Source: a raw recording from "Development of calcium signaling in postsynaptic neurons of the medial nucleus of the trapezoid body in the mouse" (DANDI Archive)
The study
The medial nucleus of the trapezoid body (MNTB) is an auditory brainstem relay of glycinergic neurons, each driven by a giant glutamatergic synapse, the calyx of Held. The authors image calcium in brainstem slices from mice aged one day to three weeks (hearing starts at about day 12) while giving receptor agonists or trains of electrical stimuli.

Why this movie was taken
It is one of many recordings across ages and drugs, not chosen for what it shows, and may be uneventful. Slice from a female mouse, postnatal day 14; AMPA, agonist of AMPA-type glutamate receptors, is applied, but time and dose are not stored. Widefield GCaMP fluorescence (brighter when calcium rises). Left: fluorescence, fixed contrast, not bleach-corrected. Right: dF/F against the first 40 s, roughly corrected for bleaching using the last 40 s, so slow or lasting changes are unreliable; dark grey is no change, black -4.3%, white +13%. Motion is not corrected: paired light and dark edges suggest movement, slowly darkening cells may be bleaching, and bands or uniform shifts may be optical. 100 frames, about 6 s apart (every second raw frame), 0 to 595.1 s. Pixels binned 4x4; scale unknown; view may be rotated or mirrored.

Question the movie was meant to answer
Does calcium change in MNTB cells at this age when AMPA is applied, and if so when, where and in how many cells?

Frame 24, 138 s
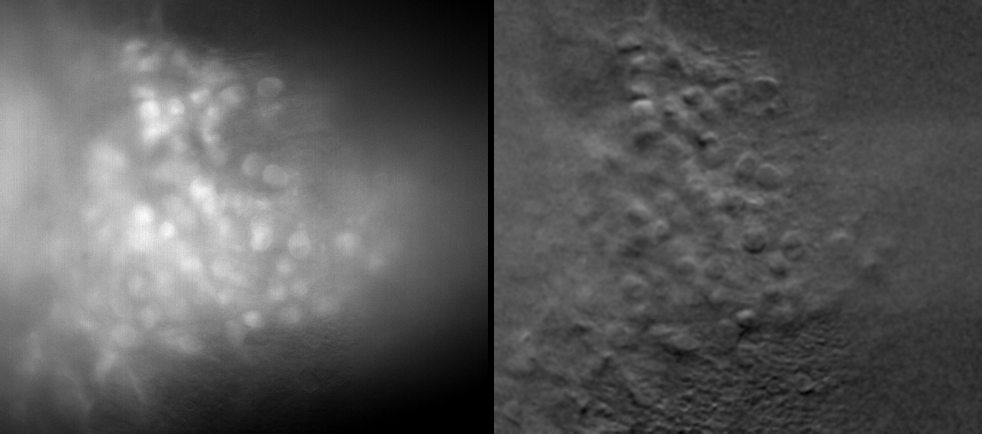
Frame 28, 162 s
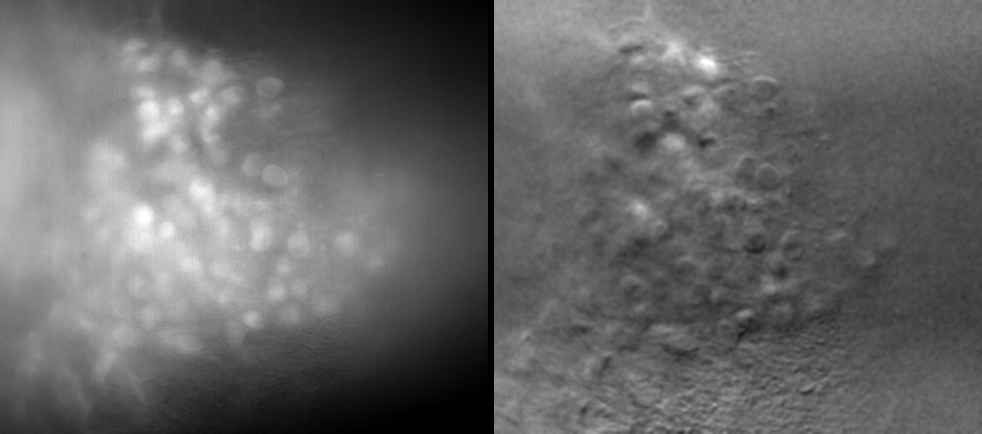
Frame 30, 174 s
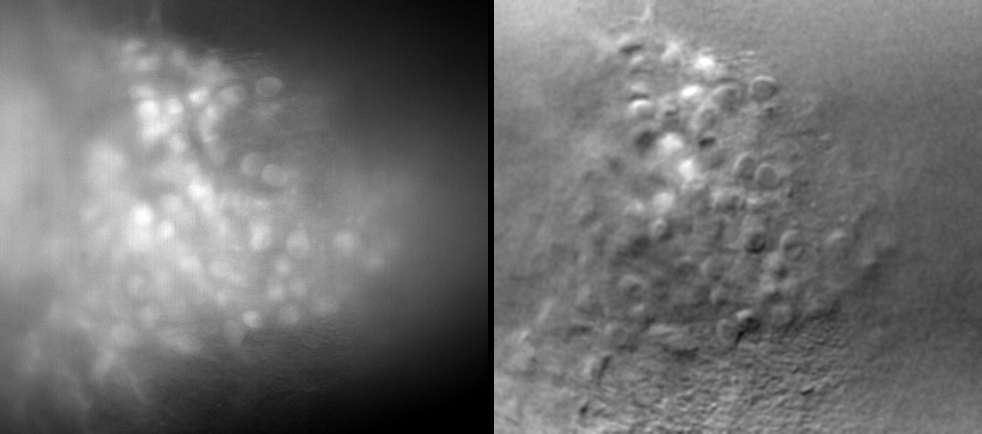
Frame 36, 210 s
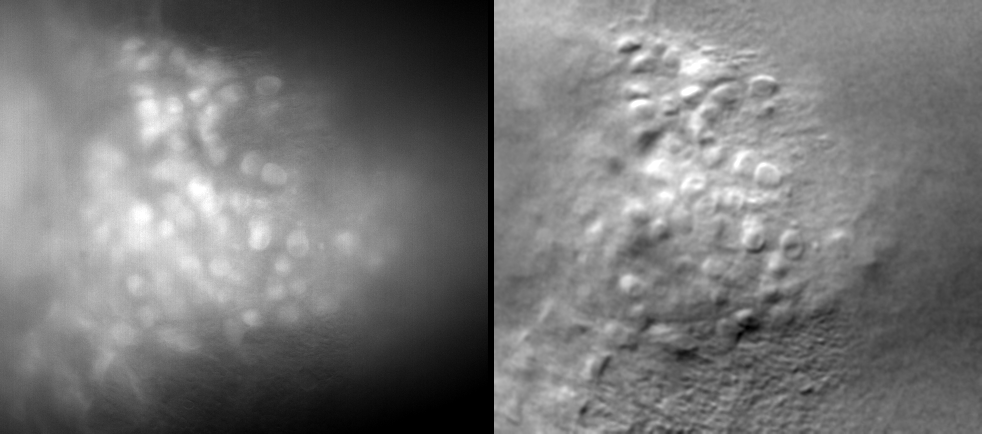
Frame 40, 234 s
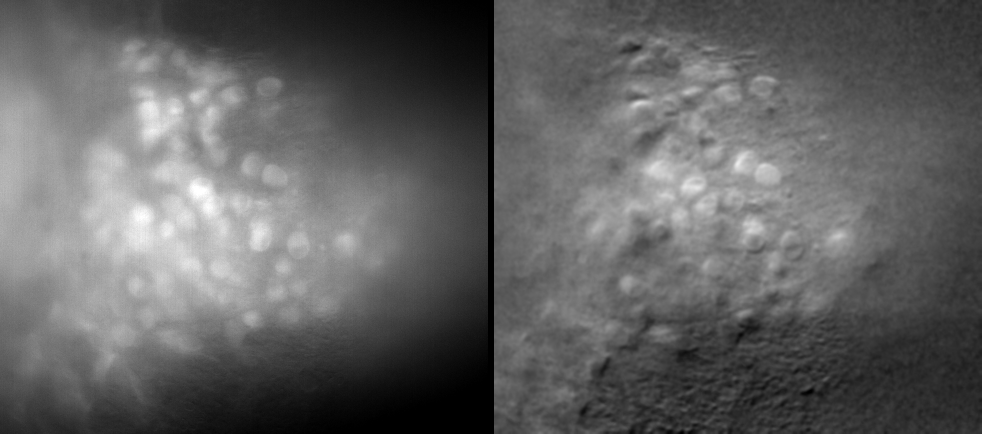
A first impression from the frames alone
Neurons rise one after another, and later risers stay up longer. Frames: from 150 s somata fill singly with no matching dark side. By the notes' timing, early risers last about 30 s and many late ones about a minute, while some somata never rise above the glow. Established: bath AMPA acts directly on the postsynaptic cell, and AMPA receptors desensitise while low-threshold potassium currents oppose depolarisation. Inference: a slow concentration ramp may meet a different calcium-entry threshold in each cell, and cells reached slowly may hold calcium longer. The link between onset order and duration is not explained by the background.

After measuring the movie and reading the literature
Brain cells answer AMPA at staggered times
When AMPA washed over a slice of mouse hearing tissue, 26 of 94 measured cell positions lit up at different times over about two minutes, and the later ones tended to stay lit longer in this slice, but a second slice did not show that link and its cause was not tested.

The link between late onset and long duration did not repeat: 0 of 1 other testable slices show it (16244284; rho -0.10 to 0.30, n 18-27). No test of drug arrival, cell threshold or desensitisation can be made from these movies. What follows concerns one P14 slice.

MNTB neurons there answer AMPA one after another. After registration and glow subtraction, 26 of 94 candidate somata rise clearly, with half-rise times from 147 to 279 s. Whole somata fill, unlike the paired edges of movement. The apparent sweep from dense cluster to far side belongs to blurred glow; the 26 somatic onsets have no planar order (R2 0.04, p 0.65).

Responses last at least 40 s in 2 of 9 early cells and 13 of 17 later ones. The correlation is 0.62 (95% CI 0.29-0.84) with the annulus, and 0.48 (0.03-0.80) and 0.53 (0.21-0.74) in two joint fits of cells and background. It is not robust to every choice. It is negative without glow removal, near zero with 75% removed, not significant with the tightest ring, and weak for equivalent width. Widefield projection could have made it: cells of equal duration give +0.30 to +0.58 if somata receive 70-90% of surrounding glow. Measured coupling is near 100%, and the joint fit's own equal-duration simulation gives no positive correlation, so I favour a real but uncertain relation in this slice.

Later cells also rise more slowly. With rise time held constant, onset explains little of duration (partial rho 0.08-0.14). A drug pulse arriving late and spread out would do this; the drug was bath-applied and slices fill faster near the surface. But a sharpness proxy for depth did not predict onset, and in 16244284 rise time did not predict duration. Cell thresholds predict slow rises too, so cause remains untested. Rise time is barely resolved at 6 s per frame. The reader's appeal to desensitisation is weakened by the source's statement that it is absent by P16-18.

The nearest paper is the source, PMC13679670. It averages 8-12 cells and reports amplitude and area; by caption Fig. 2A shows individual AMPA traces, which may already display the staggering. In the passages read it does not relate onset to duration. Staggered agonist responses are known in hippocampus (PMC12839610). What is left as new is a relation seen in one slice and not in another.

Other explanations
1) Glow or subtraction bias makes the correlation, about 30%. For: if the soma receives 0.7-0.9 of the ring's glow, equal-duration cells give +0.30 to +0.58; the sign changes with subtraction and the tightest ring is not significant. Against: coupling in 43 low-response ROIs has median 1.02 (5-95%: 0.84-1.25), where that null is -0.18 to -0.40; the joint fit's simulated equal-duration null is +0.02 to -0.45. That simulation has idealised discs and blur and covers few scatter settings.
2) Cell-to-cell thresholds or excitability on a slow ramp (the reader's inference), about 20%. For: neighbours respond at different times with no planar order. Against or missing: no concentration, voltage or threshold measured; the source says desensitisation is absent in MNTB by P16-18, which weakens but does not exclude it at P14.
3) Movement, focus or weak-signal widening, about 10%. For: drift peaks at frames 36-37; later cells are fainter (amplitude-onset rho -0.52) and fainter cells are wider (-0.62); in one joint fit holding amplitude constant leaves 0.17. Against: the annulus and the other joint fit keep 0.45 and 0.52 given amplitude; motion/defocus terms keep 0.60-0.70; onset <222 s keeps 0.34-0.60 with the wider rings.

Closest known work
PMC13679670 (opened, read in part; nearest): same recordings and drug. It reports DNQX-sensitive AMPA calcium responses and, by caption, individual traces. Left as new: onset against duration for each cell, found in one slice and not in a second.
PMC12839610 (opened at passages): hippocampal neurons respond non-simultaneously to domoic acid and other stimuli, some with about 80 s delay; GABAergic cells with calcium-permeable kainate/AMPA receptors lead. Same: staggered agonist responses. Differs: region, mixed cell types, GABA-dependent delay; no onset-duration relation in the passages read.
PMC4045546 (opened at passages): slow drug equilibration in slices, faster near the surface. Same: delivery delay. Differs: other drugs, field potentials, tens of minutes.

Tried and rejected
Tests the claim needs. Done: registration, glow removal by annulus and by joint fit, equal-duration nulls, rise-time and amplitude controls, one second slice. Came out against: the second slice (0 of 1), the rise-time control, tightest ring, equivalent width, 0-75% subtraction. Cannot be run: drug arrival at each cell (co-applied dye), tetrodotoxin, cyclothiazide, patch recording, cell depth, drug-free control.
Could processing have produced it? Widefield projection sums deep cells into every soma and can set the sign of the correlation. Measuring one number per cell involves no averaging across cells, but late-baseline choice changes late widths. Excerpting to every second raw frame (6 s) limits rise time, not 30 against 48 s widths; 8-bit display values were converted back to intensity with gamma 1/1.2, checked by slope 1.05 and r 0.999 against the dF/F panel.
Rejected: unsubtracted traces (equal-duration null gives -0.79 to -0.88). A first annulus null gave -0.15 to -0.39, but the semi-empirical null showed positive bias is possible. Non-responders were not pursued because low-signal ROIs may be out of focus. Checks failed on code errors and were rerun as 13 and 39.

